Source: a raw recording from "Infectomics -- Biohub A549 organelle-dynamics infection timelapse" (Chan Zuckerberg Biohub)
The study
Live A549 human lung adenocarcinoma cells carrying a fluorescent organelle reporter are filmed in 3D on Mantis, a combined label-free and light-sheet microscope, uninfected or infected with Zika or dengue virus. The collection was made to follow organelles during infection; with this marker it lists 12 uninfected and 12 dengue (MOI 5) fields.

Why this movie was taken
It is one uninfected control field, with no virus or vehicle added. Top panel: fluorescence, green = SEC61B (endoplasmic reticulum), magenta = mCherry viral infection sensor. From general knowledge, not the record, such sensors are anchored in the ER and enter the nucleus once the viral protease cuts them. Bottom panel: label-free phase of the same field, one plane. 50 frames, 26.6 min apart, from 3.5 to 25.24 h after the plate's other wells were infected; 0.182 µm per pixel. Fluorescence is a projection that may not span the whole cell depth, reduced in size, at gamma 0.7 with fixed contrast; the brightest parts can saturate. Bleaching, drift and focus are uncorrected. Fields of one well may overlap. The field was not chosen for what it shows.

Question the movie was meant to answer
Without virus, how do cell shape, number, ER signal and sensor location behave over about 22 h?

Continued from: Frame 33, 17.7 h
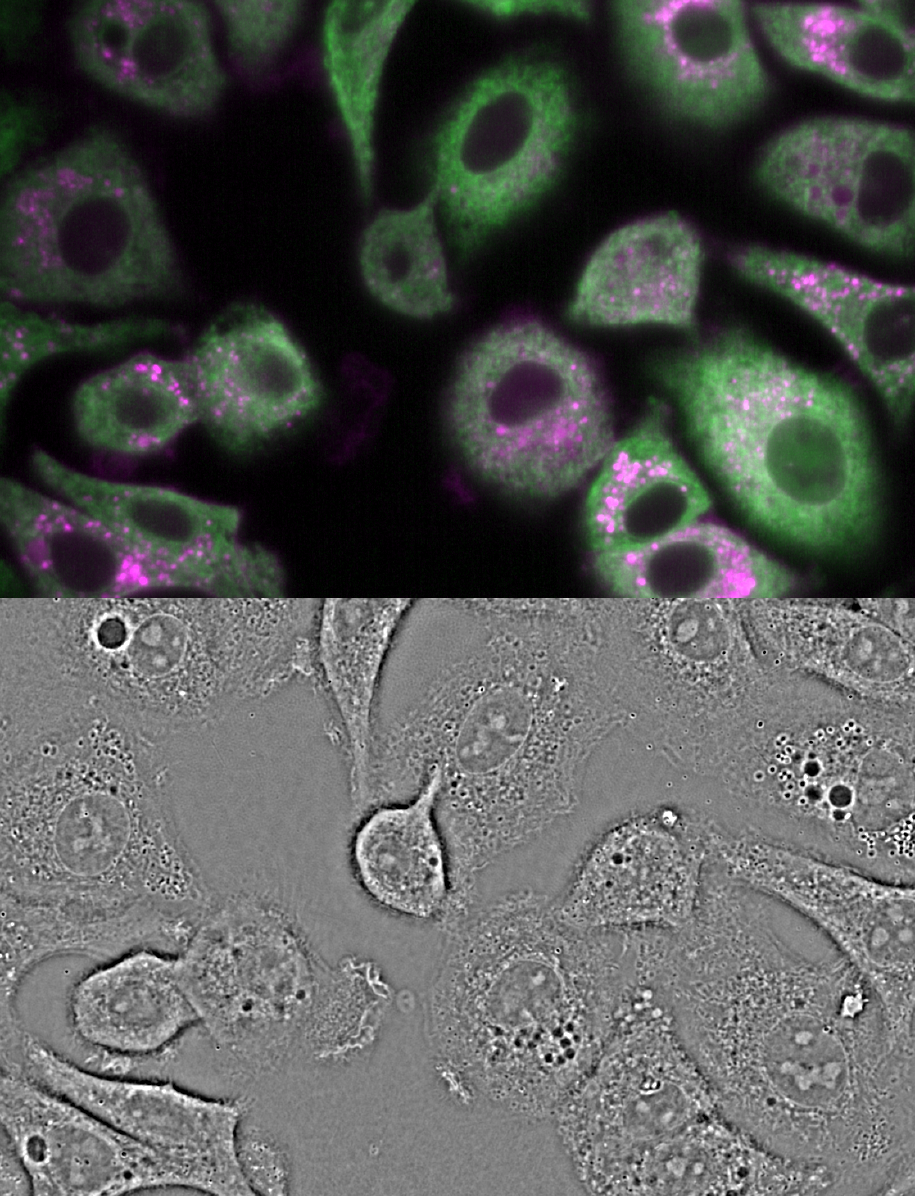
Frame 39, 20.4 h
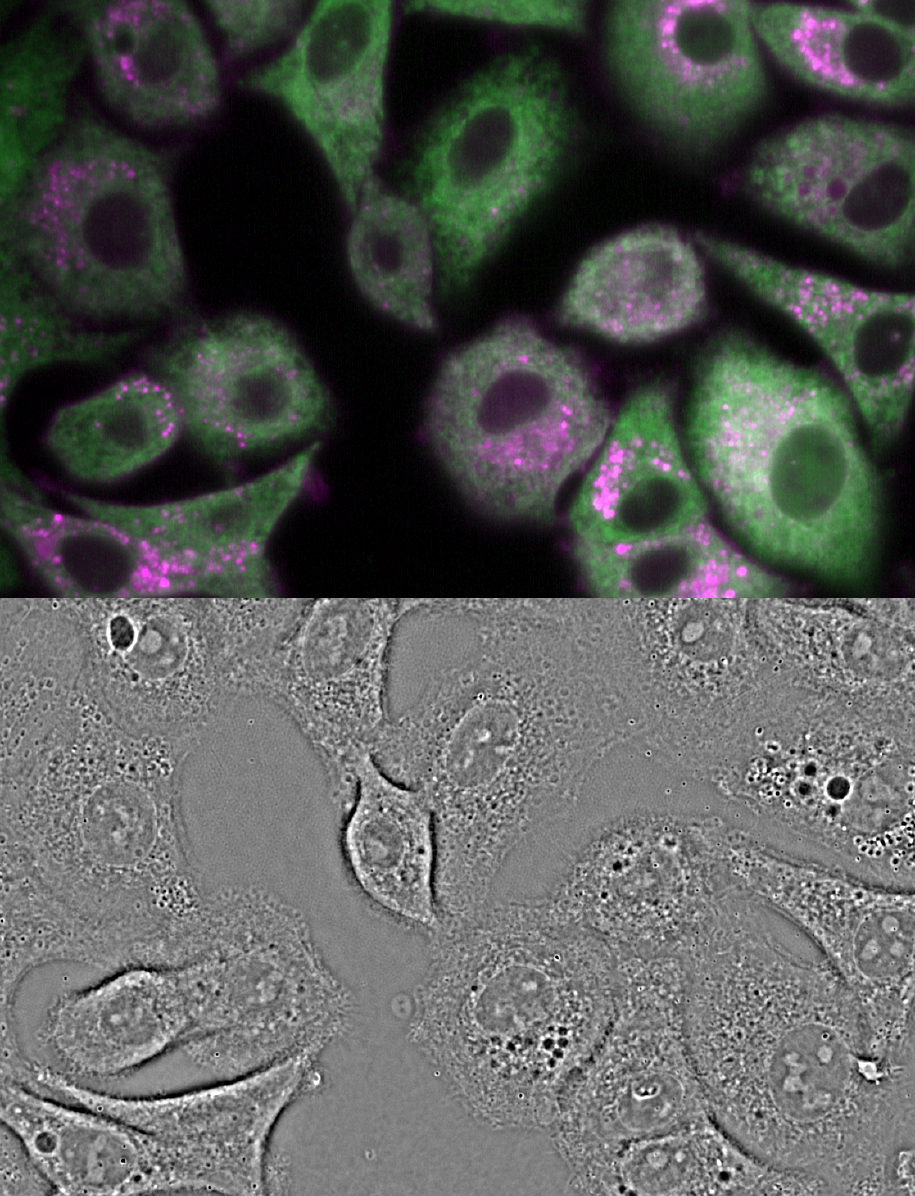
The cells are still trading anchorage for spreading, and no division is visible. The oval cell and the brightest cell stay drawn out toward each other until 19.5 h, when the oval cell's side is a ragged, concave edge. By 19.9 h both have pulled back their ER-filled corners and become rounded. Such a near-simultaneous release suggests a shared attachment gave way under actomyosin tension, though independent retraction is possible. Phase still shows thin margins around both, so the thick cell body withdrew more than the whole cell.

The small tethered cell finally elongates into a spindle with a clear nucleus by 20.4 h, still thick-edged in phase. It did this without dividing, which strengthens the case against mitosis. Above it, the tapered cell broadens and its nucleus moves into view.

The late-spreading sister's neighbour renews its ruffled lamella at 18.6 h, then settles into a broad, flat edge. The sister itself gains little area and keeps a thick edge, its mCherry puncta gathered near their contact. Sensor exceeds cytoplasmic levels in no nucleus, so these shape changes again occur without its activation.

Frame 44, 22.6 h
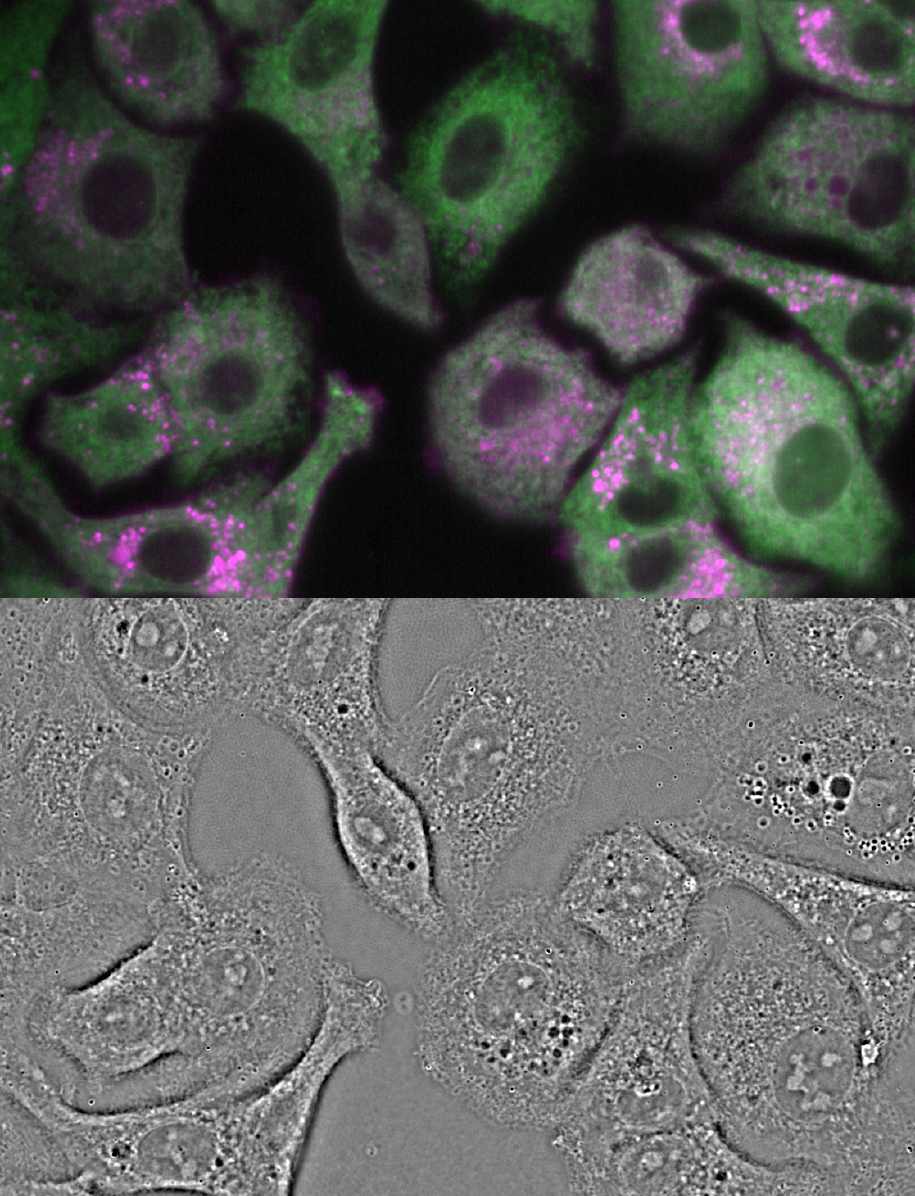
The cells show more clearly how a protruding edge and the ER advance in sequence. The late-spreading sister's neighbour pushes an mCherry-bearing, SEC61B-poor lamella into free space at 20.8–21.2 h. Its ER-filled body then moves that way and reaches toward the large cell above by 22.6 h. Actin assembly probably drives the membrane first, with ER following along microtubules. The sister itself at last flattens, losing most of its thick edge by 22.6 h.

The drawn-out cell below, which is the smaller sister, turns its corner into a thick arm. SEC61B fills the arm by 21.2 h, while mCherry-rich ruffles recur at its tip, and its own nucleus stays faintly visible at the arm's base. The puncta-rich cell it overlaps shifts its nucleus toward the arm, consistent with migration.

The oval cell becomes polygonal with concave sides and loses its thin margin, suggesting tension on fewer adhesions. In the top-left cell, the remaining vacuole shrinks from about 15 to 3 µm² in section and its ER-free hole closes. The adjoining nucleus and nucleoli stay sharp in the same plane, so it is probably losing fluid or membrane rather than drifting out of focus.

No division is visible, and no nucleus accumulates sensor above its cytoplasm.

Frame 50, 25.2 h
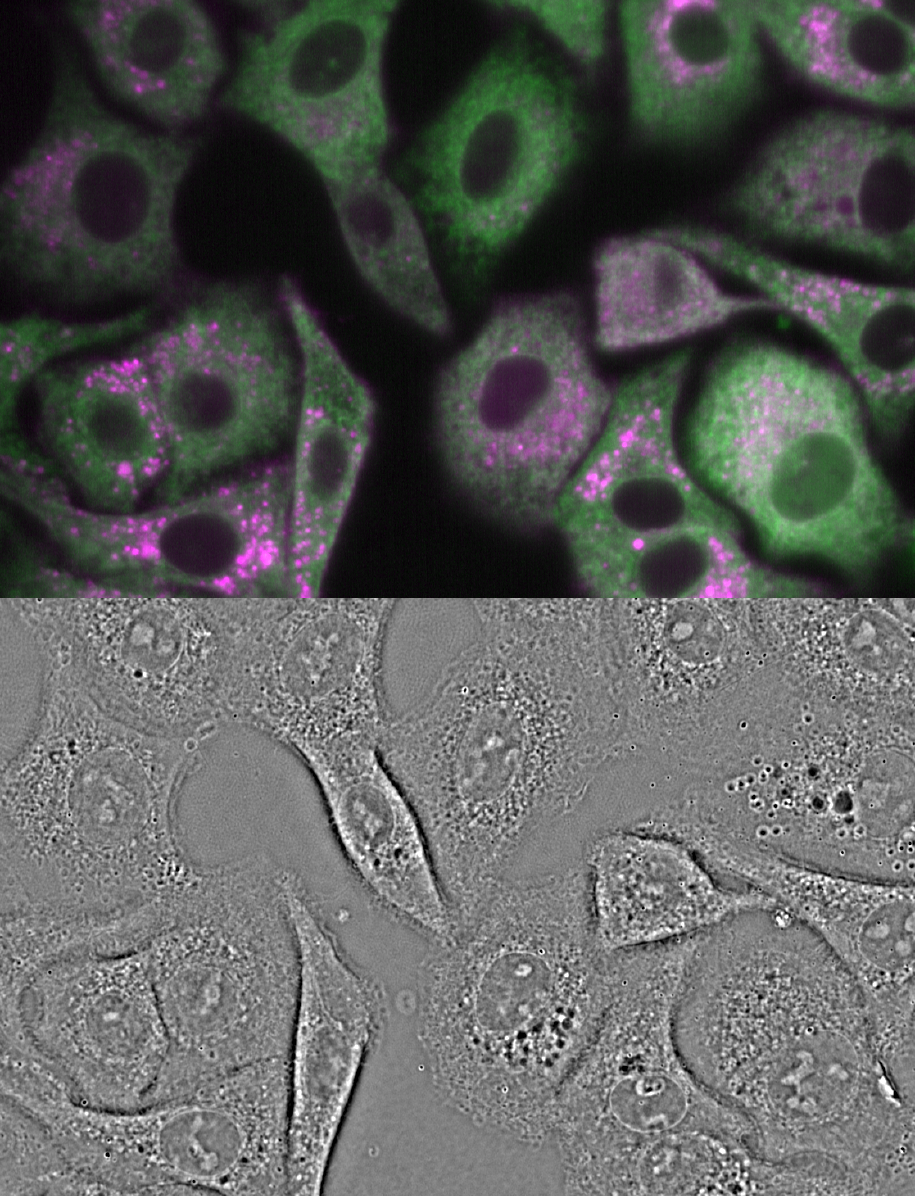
The smaller sister is separating from the puncta-rich cell it had overlain. Its own nucleus, faint at the base of the thick arm, becomes distinct at 23.0 h and sharpens as a gap opens between the cells from 24.8 h, leaving a thick-edged spindle. Neither cell rounds, and the two nuclei belonged to separate cells before they overlapped, so this is migration past a neighbour and not division. mCherry puncta now lie in rows along the spindle's length, as expected for lysosome-like compartments on aligned microtubules.

The late-spreading sister loses its concave sides, and its puncta spread from the contact to encircle much of the nucleus. The top-left cell's last large vacuole is gone by 23.5 h. The oval cell re-polarises into a triangle, its taper anchored beside the right-hand cell, probably under actomyosin tension.

Over 22 h, this control shows two divisions, continual reshaping and an ER that persists throughout. Sensor puncta move and cluster, but no measurable nucleus exceeds about 0.8 of the mCherry level in its surrounding cytoplasm.

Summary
A549 cells move and divide by coupling actin and adhesions at the edge to an ER that fills the cell body. At 3.5 h, SEC61B marks a perinuclear network, while much of the mCherry sensor sits in puncta, probably lysosomal. From 3.5 to 8.4 h, cells ruffle, spread and abruptly release tails, leaving retraction fibres. Many new lamellae carry mCherry but little SEC61B, so membrane probably advances before ER; the brightest cell's ruffles are an exception. The top-centre cell rounds at 8.4 h and is two cells at 8.8 h; the lower-left cell is a sphere at 10.6 h and two unequal cells at 11.0 h. These daughters re-spread out of step: the smaller is flat by 14.6 h, while its larger sister begins at about 15.5 h and flattens only by about 22.6 h. Later cells migrate, pull against one another and flatten, probably under actomyosin tension. The oval and brightest cells release together at 19.9 h, and the smaller sister, having overlain a neighbour, separates from it as a spindle from 24.8 h. In the top-left cell two large vacuoles become one at 17.7 h, which shrinks away by 23.5 h. The ER persists throughout.

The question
The movie answers this largely for one field. Shape changes continually, with repeated rounding, tail loss and re-spreading (6.6, 8.4, 14.6, 20.4 h). Number rises by two divisions (8.8 and 11.0 h); no death is evident, though cells at the field edges prevent an exact count. SEC61B stays perinuclear and reticular. Its typical level within cells falls by about 30%, and by 36% in a second control field of this well, so bleaching or imaging is likelier than ER loss. The sensor remains cytoplasmic, in puncta and diffuse: nuclear mCherry is typically 0.44 of the surrounding cytoplasm and never above 0.8, whereas nuclei in a dengue field of this set reach 2.3–2.8 by 10.6 h. The vacuolated cell's nucleus looks mCherry-tinted (17.7–25.2 h) because SEC61B over it falls; its own mCherry hardly changes. A similar published sensor also showed no nuclear rise in uninfected cells [PMC9640912]. One field cannot give rates or variability.

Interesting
1. The vacuolated and oval cells shift from discrete mCherry puncta toward diffuse signal: punctate signal falls from about 25% to 15% and from 27% to 11% of the cell's mCherry. The compact pair stays strongly punctate, and an upper-right cell keeps mCherry-filled bodies to the end. Sensor may be leaving degradative compartments, or its turnover may be changing. I am moderately sure of the shift, but not its cause; falling SEC61B exaggerates it to the eye, and focus and bleaching could contribute. Test with LysoTracker or LAMP1, bafilomycin and full 3D stacks.

2. The lower-left division is unequal (about 16 and 13 µm across), and the larger sister, with the largest mCherry body, re-spreads some eight hours after the other. Its 2.4-fold share of puncta roughly matches its volume, so size, local space or adhesion may matter more than puncta. The delay is clear; any cause is speculative from one pair. Test by tracking many sister pairs with lysosome and focal-adhesion markers.

3. The brightest cell's nucleus keeps an even SEC61B-reporter signal, 0.5–0.7 of its cytoplasm throughout, while the vacuolated cell's falls to about 0.2. Its ruffles carry the reporter too, which favours a soluble fraction from overexpression; nuclear envelope above and below could add to the nuclear part. I am confident of the pattern, less of its source. Test with optical sections, a nuclear-envelope marker and immunoblotting for free fluorescent protein in sorted bright cells.

